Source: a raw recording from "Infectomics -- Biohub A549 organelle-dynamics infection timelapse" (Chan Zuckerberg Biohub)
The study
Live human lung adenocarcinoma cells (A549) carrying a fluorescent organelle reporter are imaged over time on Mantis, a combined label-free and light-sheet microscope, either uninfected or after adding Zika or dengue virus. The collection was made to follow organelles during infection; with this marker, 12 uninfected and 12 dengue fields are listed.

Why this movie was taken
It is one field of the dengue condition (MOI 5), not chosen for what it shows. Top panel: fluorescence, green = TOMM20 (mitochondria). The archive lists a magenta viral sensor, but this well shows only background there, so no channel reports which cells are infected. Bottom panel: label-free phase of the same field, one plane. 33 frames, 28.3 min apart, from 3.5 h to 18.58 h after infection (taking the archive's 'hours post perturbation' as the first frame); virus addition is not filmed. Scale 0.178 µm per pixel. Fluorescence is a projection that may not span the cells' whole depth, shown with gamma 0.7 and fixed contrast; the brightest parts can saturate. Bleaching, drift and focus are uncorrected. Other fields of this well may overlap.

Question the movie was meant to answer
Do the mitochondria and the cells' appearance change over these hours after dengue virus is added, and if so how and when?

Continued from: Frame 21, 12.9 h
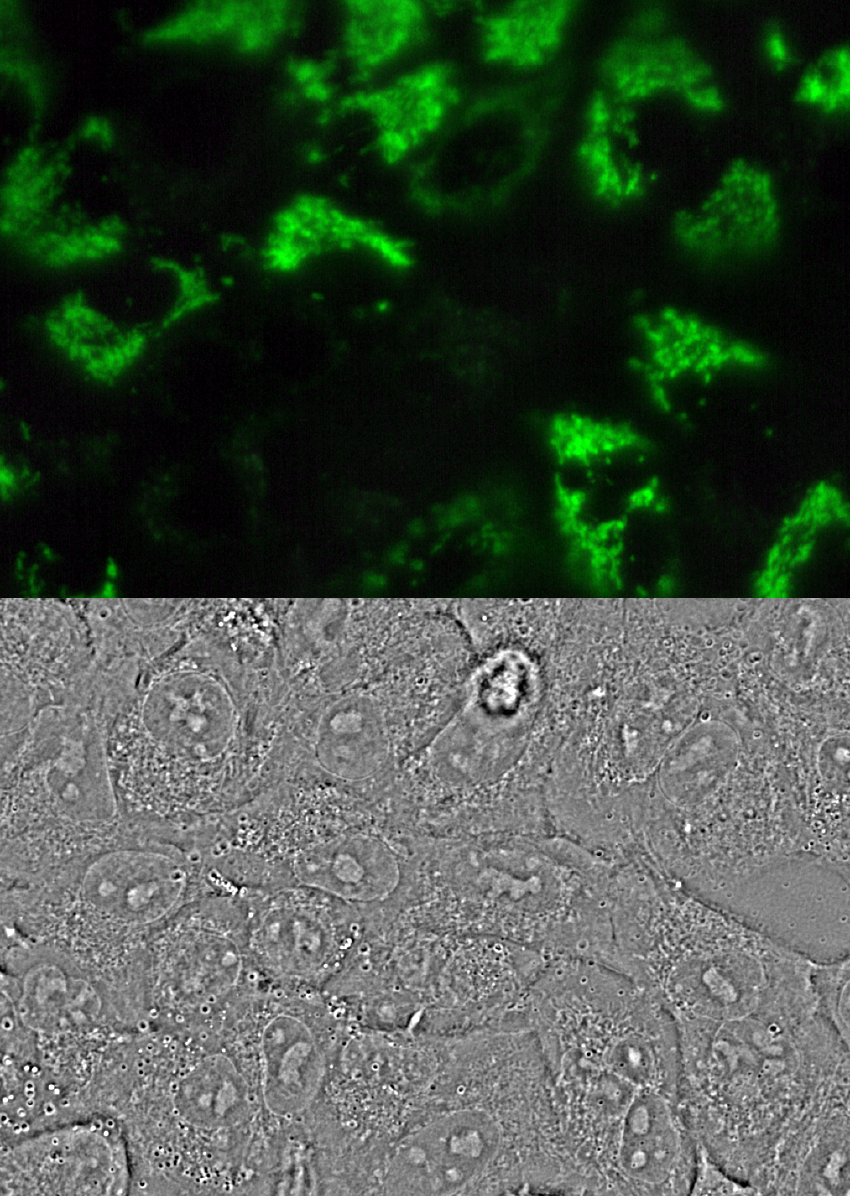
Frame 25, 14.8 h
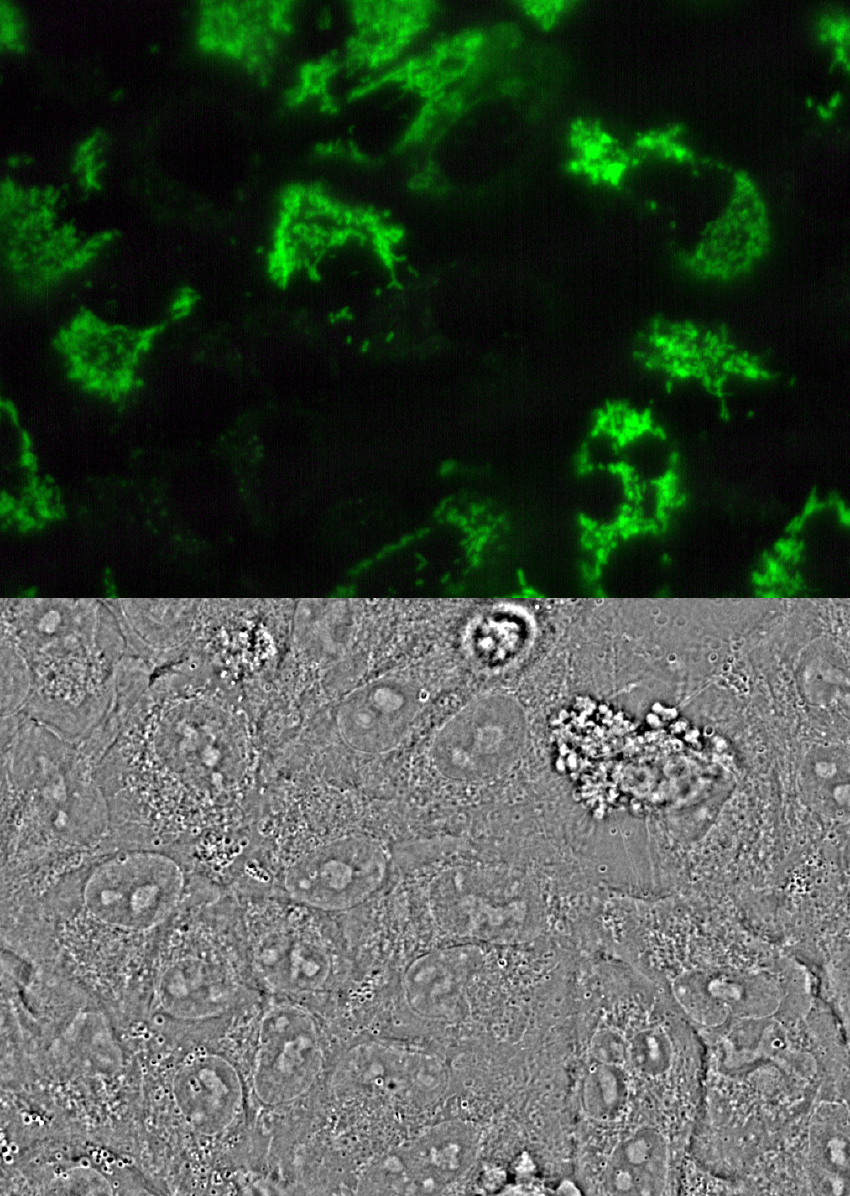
The three-nucleoli A549 cell abruptly contracts and blebs, probably apoptosis. It is flat through 14.3 h, with its mitochondria still a broad crescent, while spreading cells nearly close the gap. By 14.8 h it is a mass of coarse blebs about 32 µm long, with fine streaks below it that may be retraction fibres. Its TOMM20 signal gathers at one end into dense clumps, probably because mitochondria compact as actomyosin contracts the cell. No mitotic rounding precedes this, so post-mitotic blebbing is less likely, but its cause, viral or otherwise, cannot be told. A second blebbing cell enters at the lower edge from about 13.9 h. The older shrunken cell rounds up and slides off its neighbour's intact nucleus.

The product of the first division stays joined. One TOMM20 network wraps three small nuclei, and perhaps a larger fourth, with no visible border between the former daughters, which strengthens failed cytokinesis over close neighbours.

Elsewhere mitochondria look normal, and the central crescent extends around its nucleus. Threads resolve again at 13.4 h, so the shortening at 12.9 h was mostly focus.

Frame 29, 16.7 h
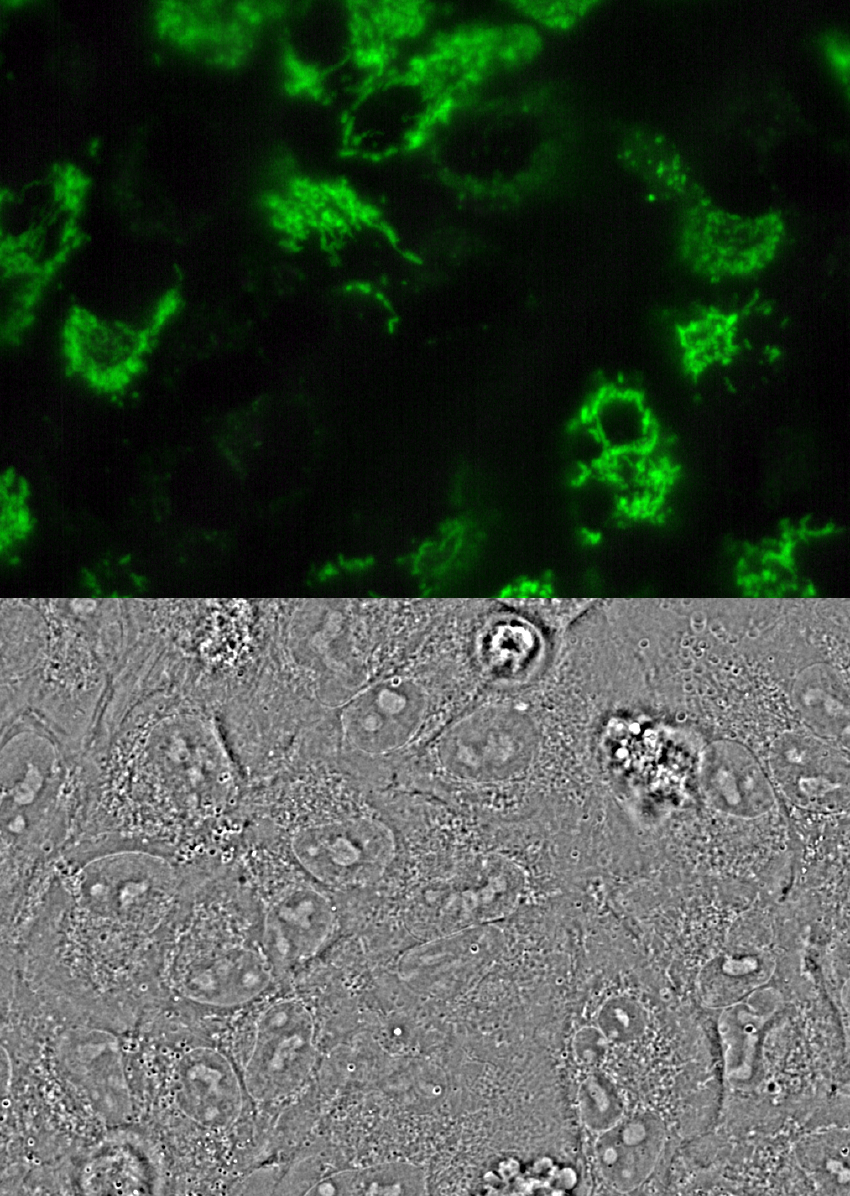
The contracted three-nucleoli A549 cell keeps collapsing instead of re-spreading, which strengthens the reading of cell death. Its blebbed mass shrinks from about 32 to 18 µm, fastest by 15.3 h, when its TOMM20 clumps break into round puncta; these then dim by more than half, far more than in surviving cells. Mitochondria probably fragment and the reporter is lost or degraded, though rising out of the projection would also dim it. As the cell draws in, a neighbour's intact nucleus appears beside it, with its own persisting TOMM20 crescent, so the damage is confined to one cell. Its cause remains unknown.

The sheet may still be dividing: at the lower-left edge a cell rounds up by 16.2 h, loses its nuclear outline and scatters its mitochondria as short pieces, as the first mitotic cell did, though the field edge cuts it off.

In surviving cells, mitochondria reorganise in different ways. The central cell's TOMM20 arm nearly encircles its nucleus at 15.8 h, then separates into a strand. In the multinucleate cell, mitochondria close into a ring around one small nucleus, while its neighbour's network compacts. A left-edge cell spreads long threads around its nucleus. This mixture argues against a uniform dengue-like shift.

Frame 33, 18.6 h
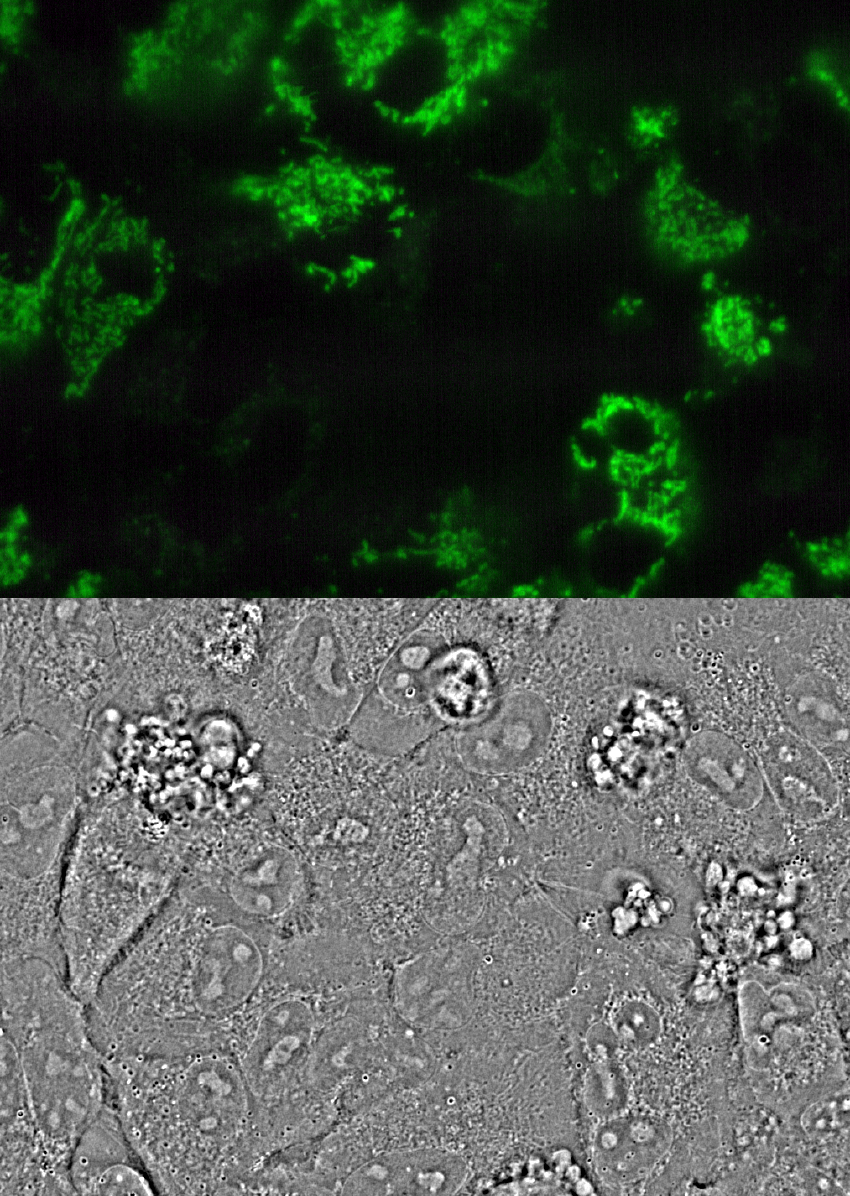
A549 cells are now dying and dividing side by side. The upper-left cell is flat at 17.2 h and a mass of blebs by 17.6 h, which break into rounder bodies by 18.6 h; its reporter is too dim to show mitochondria. The bright right-hand cell from the old gap edge follows: its TOMM20 network is still spread at 18.1 h, though in shorter pieces than at 16.7 h, then collapses by 18.6 h into a compact ball with separate clumps as the cell blebs. The central survivor's mitochondria also look shorter, so this shortening does not mark the dying cell. A smaller blebbed body beside it carries a little TOMM20 and probably broke off it. This speed fits apoptotic actomyosin contraction.

A bright TOMM20 clump reappears at the earlier dead cell, so its dimming need not mean reporter loss.

The left cell enters mitosis. Its mitochondria encircle an intact nucleus at 18.1 h; by 18.6 h the nuclear outline and nucleoli are gone, a band of condensed chromosomes lies in their place, the margins sharpen and TOMM20 scatters as short rods. This is mitotic remodelling, not a viral sign. The rounded lower-left edge cell has flattened again with a nucleus visible.

Late death is thus the clearest change in the cells' appearance. Dengue could contribute, but so could imaging stress, and no shared mitochondrial response precedes it.

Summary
A549 cells form a motile, dividing sheet in which TOMM20-marked mitochondria stay mostly as caps, crescents and partial rings around nuclei, probably positioned by microtubules. From 3.5 to 6.3 h, blebbing or rounded cells re-spread, probably after mitosis. By 7.3 h spreading cells were closing the gap, which was nearly filled by 14.8 h. Three divisions were filmed, near 9.6, 11.0 and 12.5 h; another cell probably divided at the field edge near 16.2 h, and one had formed a chromosome band at 18.6 h. In the first, mitochondria became short rods spread through the cell periphery and re-formed networks in the daughters, but these stayed bridged to 12.0 h and by 12.9 h shared one network around several nuclei, so cytokinesis probably failed. Between divisions, crescents opened, narrowed or changed sides, with threads and rods coexisting.

The cell that had blebbed at 3.5 h and recovered contracted again at 10.1 h and did not recover. Later, flat cells collapsed abruptly at 14.8, 17.6 and 18.6 h, while a blebbing cell entered at the lower edge near 13.9 h. Where the reporter was bright enough, mitochondria compacted with the collapsing cell. These deaths look apoptotic, but no death marker confirms it. Neighbours kept intact nuclei and mitochondria.

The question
The movie answers partly. Cell appearance does change: the sheet is mostly flat and intact at 7.3 h, one cell is persistently blebbed from 10.1 h, and several are blebbed or shrunken by 18.6 h, with collapses clustering after 14.8 h. Mitochondria change cell by cell, through repositioning, division and death, and I see no sustained, shared elongation or fragmentation. Apparent shortening at 12.9 h was mostly focus; some cells' mitochondria look shorter again after 17.6 h, too late to judge. Dengue cannot be assigned as the cause of death. No channel identifies infected cells, imaging stress could contribute, and such a cluster of persistent blebbed bodies was not seen in two uninfected fields or in two other dengue fields of this well, where only one cell looked shrunken and blebbed at 18.6 h. Uninfected cells also show caps, crescents and rings. In another dengue well the viral sensor gathers in most nuclei between about 10 and 17 h, without similar collapses in the frames sampled, so infection there did not by itself bring early death. Published A549 work found impaired mitochondrial fusion at 24 h with more virus (PMC4696832), after this movie ends. Subtle remodelling could be missed in dense or dim networks.

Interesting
1. Mitochondria pack down together with the cell body. In the right-hand cell, the TOMM20 network is spread at 18.1 h, in somewhat shorter pieces than at 16.7 h, and a compact ball with clumps at 18.6 h. Contraction may drive the compaction, but earlier mitochondrial permeabilisation would be invisible here, and a surviving cell shortened too. Confidence is moderate, from one clear case. Minute-scale imaging with caspase and membrane-potential reporters, with and without ROCK inhibition, would test it.

2. The first filmed division probably ends in a multinucleate cell. One daughter has two nuclear profiles by 11.0 to 11.5 h, a bridge persists to 12.0 h, and from 12.9 to 18.6 h three nuclei, perhaps four, share one TOMM20 network. I am fairly confident of the lineage, less so that the cytoplasm is continuous. A membrane label with DNA and lamin markers would test it, and uninfected fields would show whether it is common.

3. Mitochondrial caps repeatedly change sides, as in the lower-right cell between 7.3 and 8.7 h. In that cell the shift comes just before mitosis; elsewhere it could follow centrosome movement or nuclear rotation. The shifts are clear and the mechanism is uncertain. Co-imaging centrosomes and nuclei, with dynein or kinesin inhibition, would separate these.

